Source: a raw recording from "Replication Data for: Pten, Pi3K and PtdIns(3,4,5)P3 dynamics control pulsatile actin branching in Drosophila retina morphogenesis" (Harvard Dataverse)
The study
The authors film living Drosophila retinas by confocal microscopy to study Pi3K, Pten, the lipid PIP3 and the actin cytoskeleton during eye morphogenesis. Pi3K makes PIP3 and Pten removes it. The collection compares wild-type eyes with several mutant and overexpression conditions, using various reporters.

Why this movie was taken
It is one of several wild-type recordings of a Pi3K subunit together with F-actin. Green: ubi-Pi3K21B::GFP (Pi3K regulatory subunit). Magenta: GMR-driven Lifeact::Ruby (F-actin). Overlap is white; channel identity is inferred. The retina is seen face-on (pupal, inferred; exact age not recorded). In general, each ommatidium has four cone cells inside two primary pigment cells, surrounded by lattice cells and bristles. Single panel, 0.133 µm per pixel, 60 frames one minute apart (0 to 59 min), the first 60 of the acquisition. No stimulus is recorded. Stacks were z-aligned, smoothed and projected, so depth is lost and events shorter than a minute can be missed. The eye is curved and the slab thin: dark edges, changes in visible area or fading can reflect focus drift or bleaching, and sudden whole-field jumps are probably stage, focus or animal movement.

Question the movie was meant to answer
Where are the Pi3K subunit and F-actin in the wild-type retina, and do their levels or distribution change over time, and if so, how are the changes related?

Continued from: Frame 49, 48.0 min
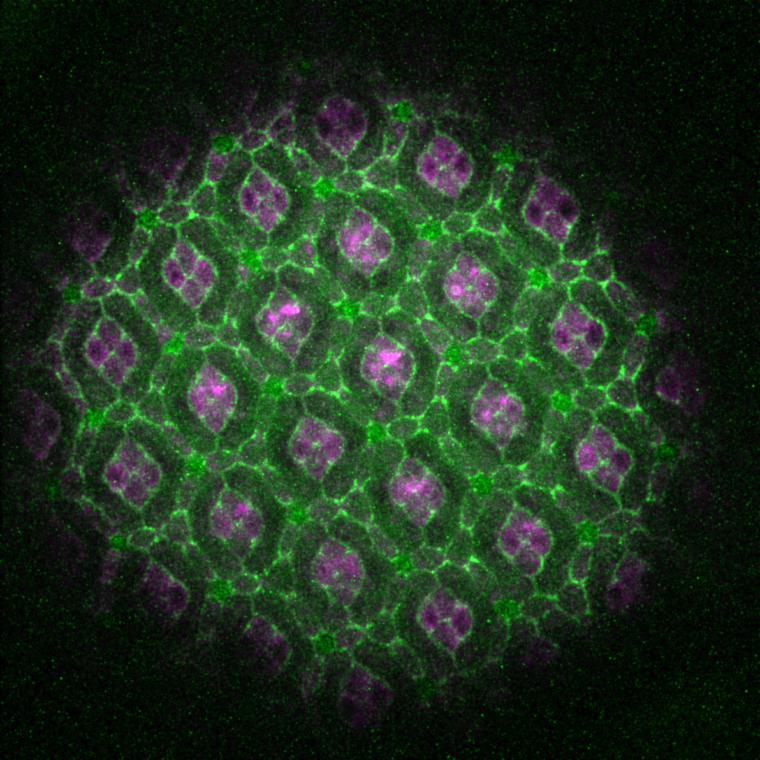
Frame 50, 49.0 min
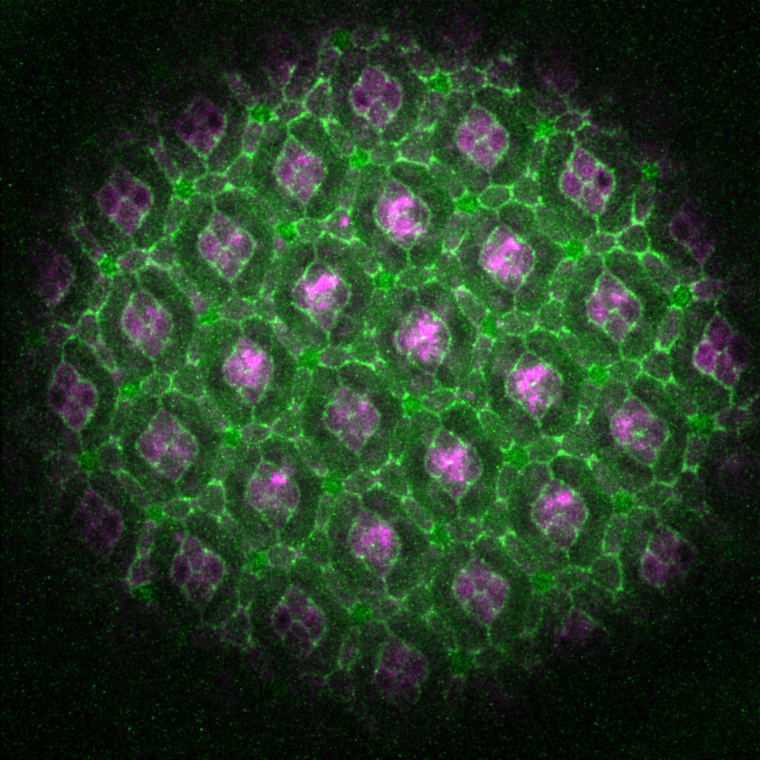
The retina jumps as one sheet, by about two fifths of the spacing between ommatidia, while its cone quartets, pigment cells, lattice cells and bristle groups keep their arrangement. As at 22 min, the step undoes most of the sideways drift that had built up, so re-centring and refocusing, or animal movement, explains it better than tissue flow.

Lifeact brightens and broadens within many central cone clusters at once, while cone quartets and lattice outlines emerge around much of the rim; Lifeact in the central lattice does not rise. A deeper section of the domed eye explains this better than a synchronized burst of actin assembly. The return of strong Lifeact also means bleaching was not the main reason the patches shrank before 48 min.

Pi3K21B shows no matching rise on cone or lattice borders, and one bright lattice vertex between upper-right ommatidia survives the jump. In the lattice cell between two upper central ommatidia, the same one that held the spot at 34 to 36 min and smaller points since, a compact Lifeact spot becomes larger and brighter than before. Because central lattice Lifeact as a whole did not rise, this probably includes a real local accumulation, though the changed section may contribute; no Pi3K21B enrichment coincides with it.

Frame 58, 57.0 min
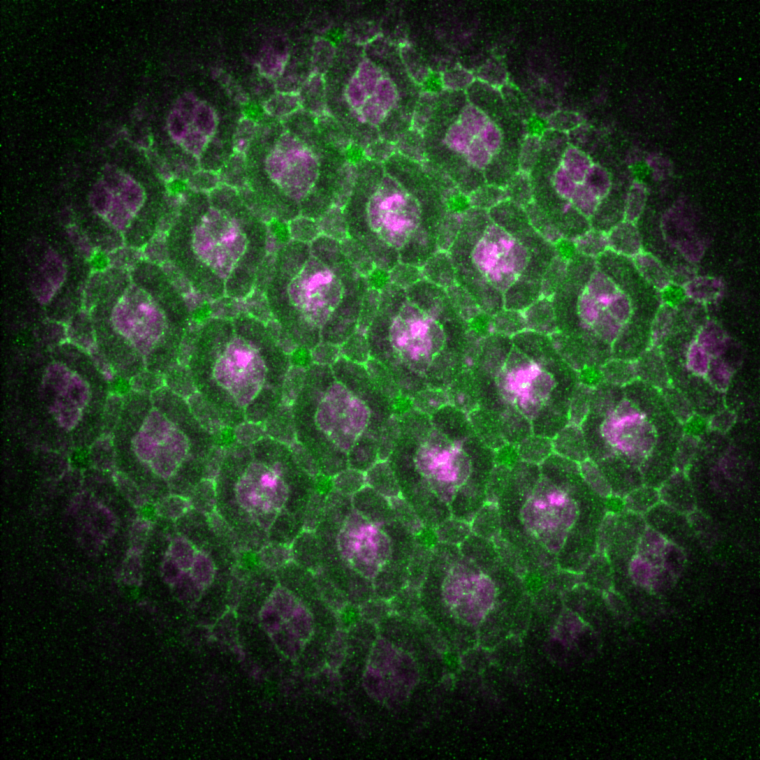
The lattice cells keep their neighbours over these eight minutes, and their Pi3K21B-lined contacts keep fluctuating without a steady trend. Below the right-central ommatidium, a cluster of lattice contacts carries bright, thick Pi3K21B around 53 to 54 min, then looks thinner and borders more open cells by 57 min. This again fits contacts compacting and relaxing, or brief recruitment, and I see no clear Lifeact pulse there.

The compact Lifeact spot noted at 49 min in the lattice between upper central ommatidia splits and weakens by 52 min, reappears once at 56 min and is not distinct at 57 min. Below a central ommatidium, the lattice cell that held spots at 13 to 14 and 27 to 31 min carries one again from 54 min, with similar small spots in two neighbouring lattice cells and another beside a bristle group. They sit inside cells, where Pi3K21B is lower than on the borders, so recurrent apical or vesicle-associated actin is more likely than contact actin recruited by the border pool.

In one ommatidium toward the right, Lifeact builds up from about 53 min into a strong patch across a quartet that was well resolved at 49 min, without an equal rise in border Pi3K21B. Because the gain is gradual and largely confined to this unit, local actin change is possible, but a slight tilt cutting deeper there is at least as likely. Patches in other central clusters persist and change shape.

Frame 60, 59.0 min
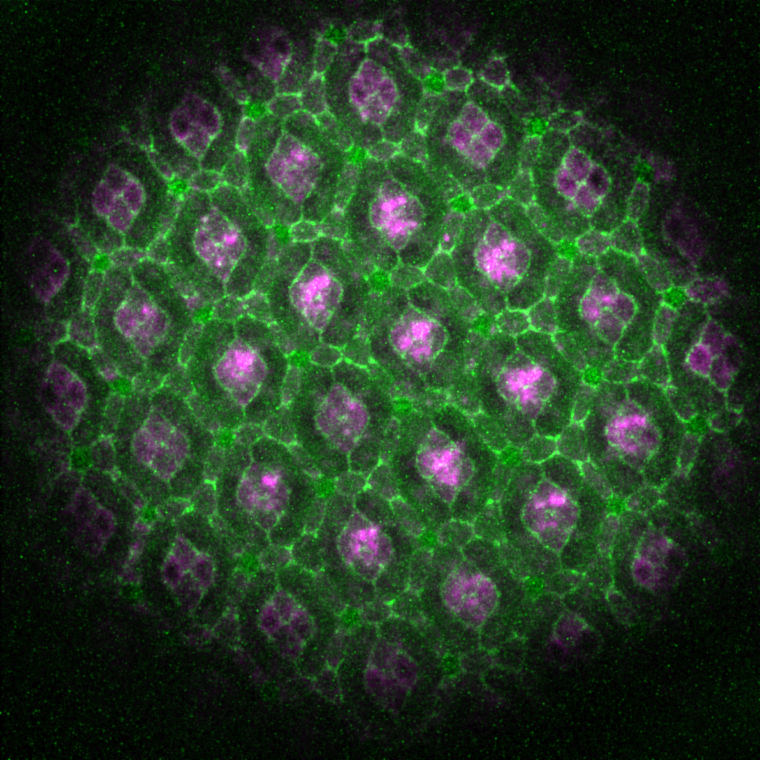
The lattice cells end the hour with the same neighbours, still adjusting Pi3K21B at individual contacts. Between central ommatidia, a cell bounded by a bright stretch at 58 min shows a crisp, lens-shaped outline at 59 min, with Pi3K21B strongest at its tips. Its apical area is not measurably larger, and several small lattice outlines sharpen at once, so a slightly changed section explains this better than widening.

A compact Lifeact spot becomes distinct at 59 min in a lattice cell between two upper central ommatidia, just beside a bright Pi3K21B contact. This is a different cell from the one that held the spots at 34 to 36 and 49 min. It may be a local apical actin accumulation. Seen in one frame only, it cannot show order or cause.

The central Lifeact patches persist, including the one that built up toward the right from 53 min. Over the hour, Pi3K21B kept a stable border and bristle-group distribution with local enrichments, most fading within a few minutes and some lasting longer. Although few pairs are obvious by eye, the two signals are linked when lattice cells are measured one by one with regional changes removed: they rise and fall in the same minute (correlation about 0.45, against zero for unrelated cells), and neither leads at this sampling. Primary pigment-cell areas show the same link, so it is not special to lattice contacts, and shared membrane folding or section changes may contribute.

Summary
The pupal retina is an assembled epithelium in which cone quartets sit inside primary pigment cells and lattice cells share small, adjustable contacts. Pi3K21B, which brings the catalytic subunit to activated membrane partners, lines lattice and cone borders, fills bristle-group patches and has a diffuse cytoplasmic pool. Lifeact is strongest in the cone clusters, weak in the lattice and almost absent from the bristle patches. I saw no confirmed neighbour exchange in the hour. Within that stable pattern, Pi3K21B built up and thinned at individual vertices and contacts. Most fluctuations faded within about three minutes, but some enrichments lasted longer: one upper vertex from about 15 to 30 min and again at about 42 to 48 min, an oblique central contact from about 20 to 40 min, and a rim contact from about 35 to 45 min. Small Lifeact spots recurred inside particular lattice cells. Whole-sheet jumps at 22 and 49 min undid most of the accumulated drift and brightened Lifeact in cone clusters but not in the central lattice, best explained by re-centring or movement to a deeper section, perhaps reaching actin beneath the cone-cell surface.

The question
Partly answered. Localization is clear throughout: Pi3K21B at cell borders and in bristle groups, F-actin mostly within cone clusters. Both signals in the central lattice decline only slightly over the hour (roughly 10 per cent), which bleaching could explain; cone-cluster Lifeact cannot be trusted over time because it follows focus. Pi3K21B and F-actin do vary together locally. Cell by cell in the lattice, with regional changes removed, their changes correlate at about 0.45 in the same minute, against zero for unrelated cells, and a second wild-type recording, measured in small windows, gives about 0.5. Neither signal leads at one-minute sampling. The link is not specific to lattice contacts, since primary pigment-cell areas show it equally. Section changes can contribute, but bristle-patch Pi3K21B follows nearby lattice Lifeact only weakly (about 0.1, against 0.36 for lattice Pi3K21B in the same places), so a shared focus shift is unlikely to be the whole cause. Membrane and cortex gathering together would also produce it. Cause and PIP3 cannot be read here.

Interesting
First, bristle groups hold strong Pi3K21B with almost no Lifeact. The GMR driver may be weak there, or Pi3K21B may not accompany dense actin in those cells. The pattern is firm, its meaning uncertain. A ubiquitous actin marker, a membrane marker and a PIP3 sensor in the same cells would separate these.

Second, Lifeact rose before Pi3K21B peaked at two sites: the upper vertex (Lifeact up by 8 min, Pi3K21B highest at 18 to 21 min) and the end of a lattice cell abutting a bristle group (Lifeact peak 39 min, Pi3K21B peak about 44 min). Across all cells no such lead appears, so confidence is low. Faster full stacks with a membrane marker for normalization would test order; acute Pi3K inhibition would test cause.

Third, compact Lifeact spots returned in the same lattice cells: one between upper central ommatidia (34 to 36 and 40 to 51 min, briefly at 56 min) and one below a central ommatidium (13 to 14, 27 to 31 and 54 to 59 min). They shift inside the cell, away from Pi3K21B-rich borders; the spot at 59 min lies in a third cell. Medial-apical actomyosin pulses are known in these cells [PMC12848579], but compact, moving points could equally be endocytic or vesicle-associated actin. Three-dimensional imaging with myosin and endocytic markers would distinguish them.

